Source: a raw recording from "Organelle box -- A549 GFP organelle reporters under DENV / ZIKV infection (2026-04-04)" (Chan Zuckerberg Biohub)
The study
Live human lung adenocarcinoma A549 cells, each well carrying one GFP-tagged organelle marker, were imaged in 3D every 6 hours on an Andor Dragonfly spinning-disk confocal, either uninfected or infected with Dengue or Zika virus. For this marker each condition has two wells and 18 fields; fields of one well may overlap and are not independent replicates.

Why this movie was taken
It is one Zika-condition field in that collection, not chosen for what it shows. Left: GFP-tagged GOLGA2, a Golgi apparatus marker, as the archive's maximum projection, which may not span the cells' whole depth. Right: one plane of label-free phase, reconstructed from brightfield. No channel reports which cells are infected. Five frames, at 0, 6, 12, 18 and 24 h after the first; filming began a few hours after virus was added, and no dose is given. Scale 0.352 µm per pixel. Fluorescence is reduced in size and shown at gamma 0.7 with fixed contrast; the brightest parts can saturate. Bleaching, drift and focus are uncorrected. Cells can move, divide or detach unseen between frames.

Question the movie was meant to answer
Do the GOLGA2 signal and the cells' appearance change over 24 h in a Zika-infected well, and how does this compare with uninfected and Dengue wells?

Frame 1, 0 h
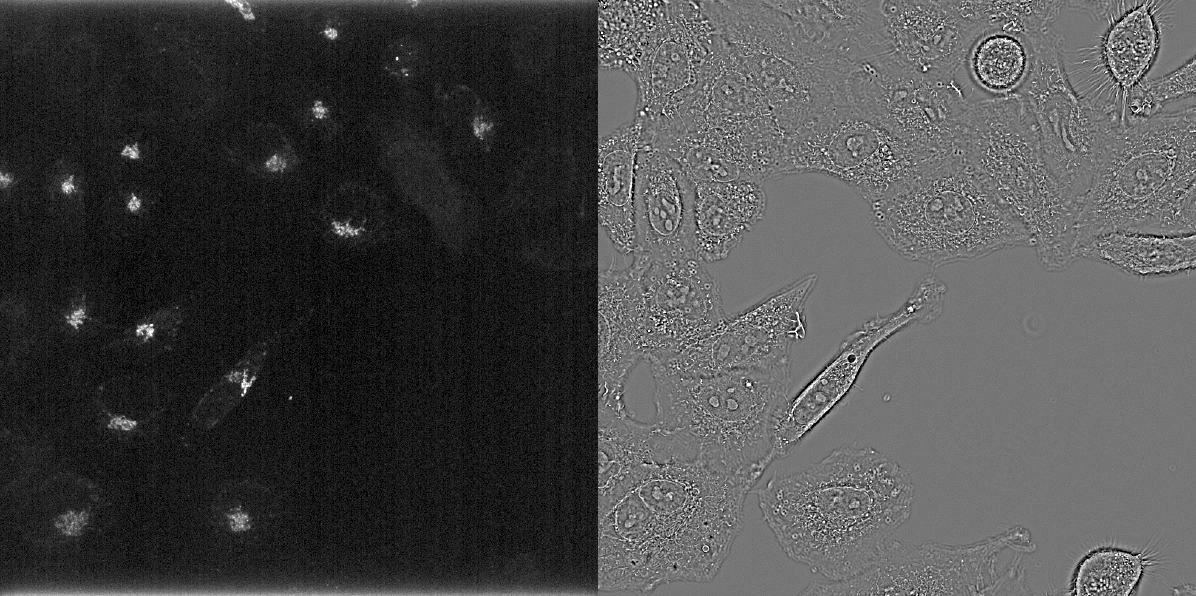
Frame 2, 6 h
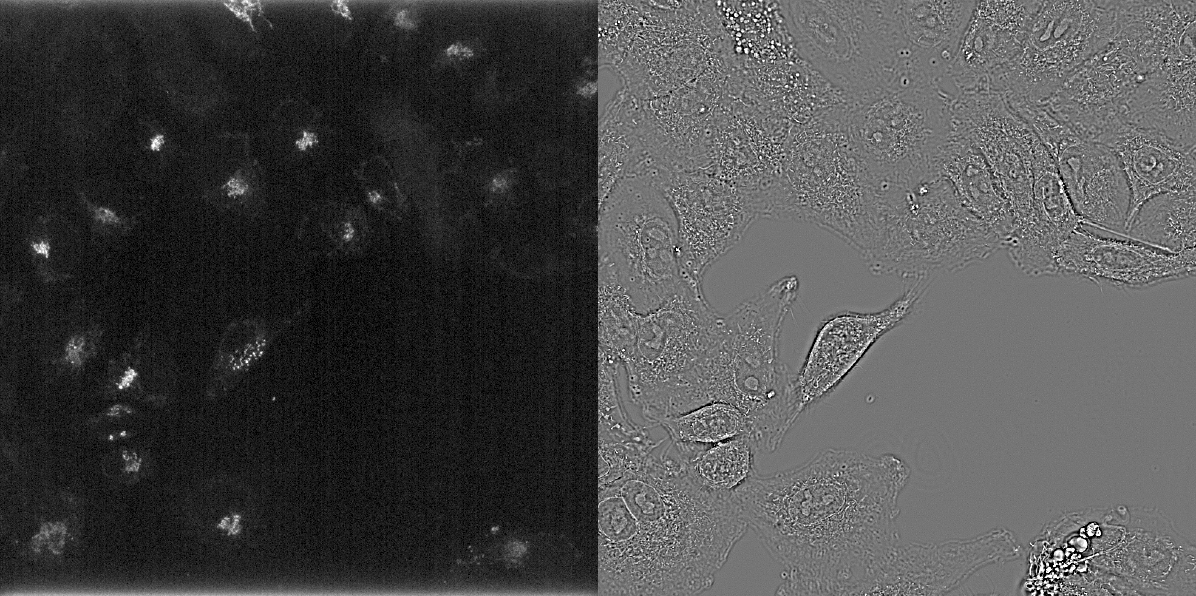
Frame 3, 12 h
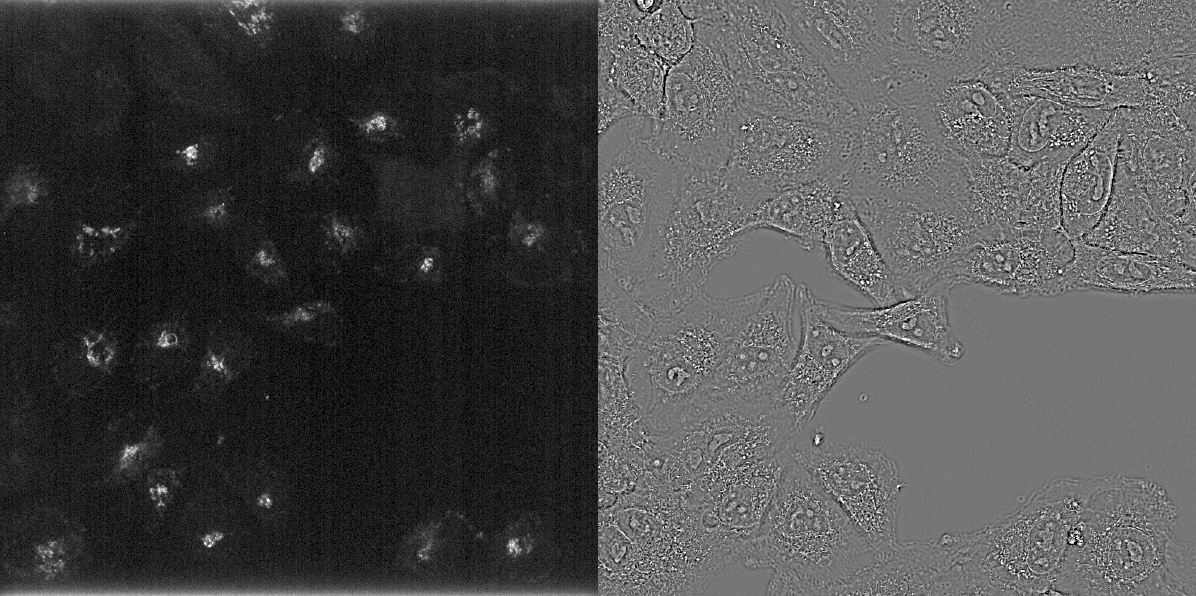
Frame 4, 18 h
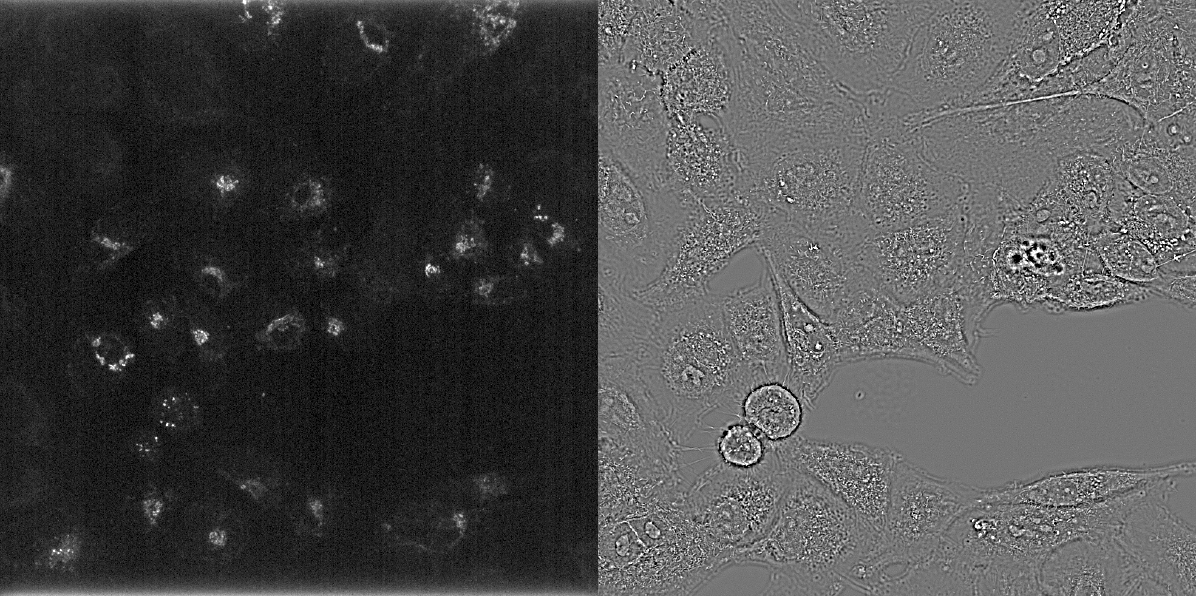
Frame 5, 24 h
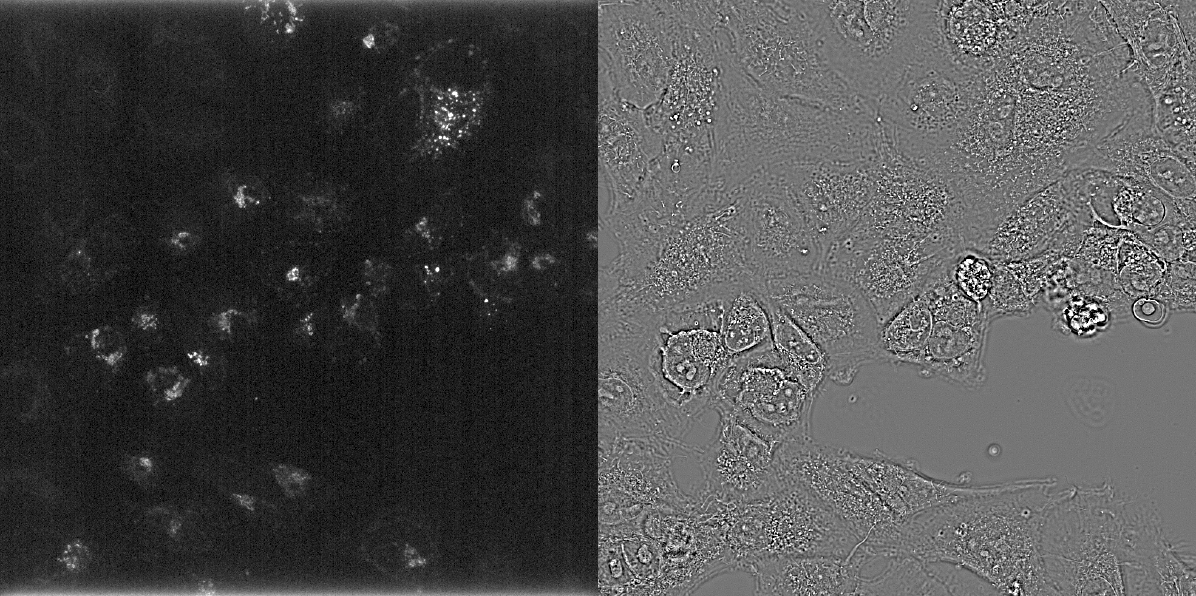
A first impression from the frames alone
A GOLGA2 ring around a granular juxtanuclear zone lasts at least 12 h, widens and breaks up. Seen: one cell carries a looped GOLGA2 ribbon about 11 µm across at 12 h. At 18 h it is a broken ring of bright pieces, about 15 by 12 µm, and at 24 h two larger pieces still bracket the same zone. Known: mitotic unlinking normally resolves much faster, and Zika can build a perinuclear ER compartment that displaces or carries Golgi (PMC8699624). Inference: a growing body beside the nucleus, possibly a replication compartment, may be pushing the ribbon open. An enlarged endolysosomal cluster or altered microtubule focus could do the same, and infection is unmarked.

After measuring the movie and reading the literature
Golgi opens into rings in Zika-exposed cells
In one Zika-exposed lung cell the Golgi forms a ring around a zone beside the nucleus that is still open, in pieces, 12 hours later; by condition-hidden eye scoring such rings made up 26 of 198 Golgi objects in three Zika fields and 1 of 139 in two uninfected fields, which fits a rearrangement already reported for Zika.

What cannot be tested comes first: no viral, ER, lysosome or centrosome marker is shown with the Golgi, and only a projection is available. Cause, the identity of the enclosed zone and its true 3D shape remain open.

What is seen: one flat A549 cell in this Zika field carries a GOLGA2 ring at 12 and 18 h and broken pieces around the same zone at 24 h. Its nucleus, with nucleoli, lies outside the ring at all three times, so this is not Golgi wrapped around a nucleus. The ring's peak radius grows from about 3.7 to 4.7 µm between 12 and 18 h but is back near 3.7 µm at 24 h, so it widens once and then breaks up. GOLGA2 signal is roughly maintained and saturation is negligible.

Is it linked to virus? With crops shuffled and condition hidden, hollow Golgis at 18-24 h were 26/198 in three Zika fields (two wells), 3/91 in one Dengue field and 1/139 in two uninfected fields. An automatic score that recognises the target gave 74/198, 29/91 and 8/139. Every Zika field lies above both uninfected fields, while all six fields start alike at 0-6 h. For Dengue the two methods disagree, so no Dengue claim is made. Objects repeat between times, blinding was imperfect and wells are few.

Results against a bold reading: the target's core is smoother in phase than its rim, which first looked like a body excluding organelles. In controls, smooth cores also occur with high-scoring uninfected objects (median ratio 0.82) and often beside compact uninfected Golgis (0.89, against 0.80 in Zika rings), so this is no viral signature. Persistence is also not general: of 12 Zika rings at 18 h, about four, including the target, still looked open near the expected place at 24 h, and only the target was followed through three frames.

The best explanation remains Golgi arranged around a juxtanuclear replication compartment. In fixed Zika-infected astrocytoma cells, GM130, the same protein, moves from one unit to the surface and/or core of a compartment beside the nucleus at 24 h (PMC8699624), and a follow-up repeats this. An endolysosomal cluster, a stress response or an ordinary ribbon loop is still possible. Projection cannot invent a dark centre, but it cannot tell a shell from a flat loop.

No paper accompanies the record. What is left as new is modest: a same-cell live sequence in one A549 cell, with ring counts by condition; neither was found in print. NS3 or dsRNA staining with ER and LAMP1, the z-stacks, and blind counts over all 54 fields would settle it.

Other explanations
1. Non-viral endolysosomal or pericentrosomal cluster, or infection-associated stress or early death without a replication body: about 24% for the target. For: 24 h cell contracted with a bright edge; a smooth core also occurs with high-scoring uninfected objects. Against: no comparable rise in uninfected fields.
2. Ordinary ribbon loop: about 10%. For: Golgi normally surrounds a centrosomal zone, and automatic positives occur in uninfected fields (8/139). Against: 1/139 by eye.
3. Ring around a nucleus: about 2%, nucleus seen outside. It does explain the brightest uninfected ring, gone as a ring 6 h later, and can inflate automatic counts, which do not exclude nuclei.
4. Mitosis: about 2%; flat cell at 12-18 h, ring or pieces in three frames.
5. Display, drift or projection artefact: about 2%. Few saturated pixels; same processing leaves uninfected fields flat. A projection cannot create a dark centre from a filled body, but can turn a shell, torus or flat loop into the same ring, and can omit Golgi outside its depth.
6. Well or density differences rather than virus: not excluded for the group; only two uninfected and two Zika wells.

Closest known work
Nearest, opened: PMC8699624. Fixed Zika-infected SNB19 cells: GM130 (= GOLGA2) changes from one contiguous unit to a more dispersed structure at the viroplasm surface and/or core in 100% of cells with mature viroplasms; viroplasm beside the nucleus, toroidal in 60% of infected cells at 24 h; Dengue slower. The Fig. 3g' caption marks Golgi surrounding the viroplasm. Same: marker, virus, place, approximate timing. Different: fixed, other cell line, infection stained. Left as new: one live A549 cell followed over three frames, and ring counts by condition.
PMC13517270 (passages opened): same Golgi placement around Zika and NS3-driven compartments, fixed SNB-19.
PMC10754076 (searched inside for Golgi/GM130): live flavivirus ER compartments; only a general Golgi mention.
PMC8648732 (passages opened): GM130 expansion/dispersal in Dengue and Zika at 48 h, fixed, not described as rings.
PMC7381349 (searched inside): no Golgi result found.
PMC8435300 (abstract only): Golgi barely visible by EM in Zika-infected glioblastoma. PMC5050342, PMC6418312 (abstracts only): ring-like Golgi/assembly compartments in cytomegalovirus.

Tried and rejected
First ring filter fired on noise and edges in all conditions. Closed-hole measure scored zero on the target itself, so its null is discarded. Third score kept because it separates the target's ring frames (0.66-0.83) from its earlier compact frames (0.30-0.35); thresholds 0.5, 0.55 and 0.6 all give Zika above uninfected. Loose eye scoring: 46/198 Zika, 11/91 Dengue, 3/139 uninfected. Smooth core as a sign of virus: rejected as specific after controls, although Zika eye rings differ modestly from uninfected compact Golgis (p 0.03, objects treated as independent, unadjusted). Dengue effect: not kept as a firm claim, eye and automatic scores disagree. Persistence as a general property: not supported; automatic drift estimates failed for some intervals there (shifts over 200 px in other3 and other5). Eye scoring followed a look at unblinded sheets, so blinding is imperfect. Object-level Fisher p values (7e-6 eye, 2e-12 automatic) are not well-level tests.

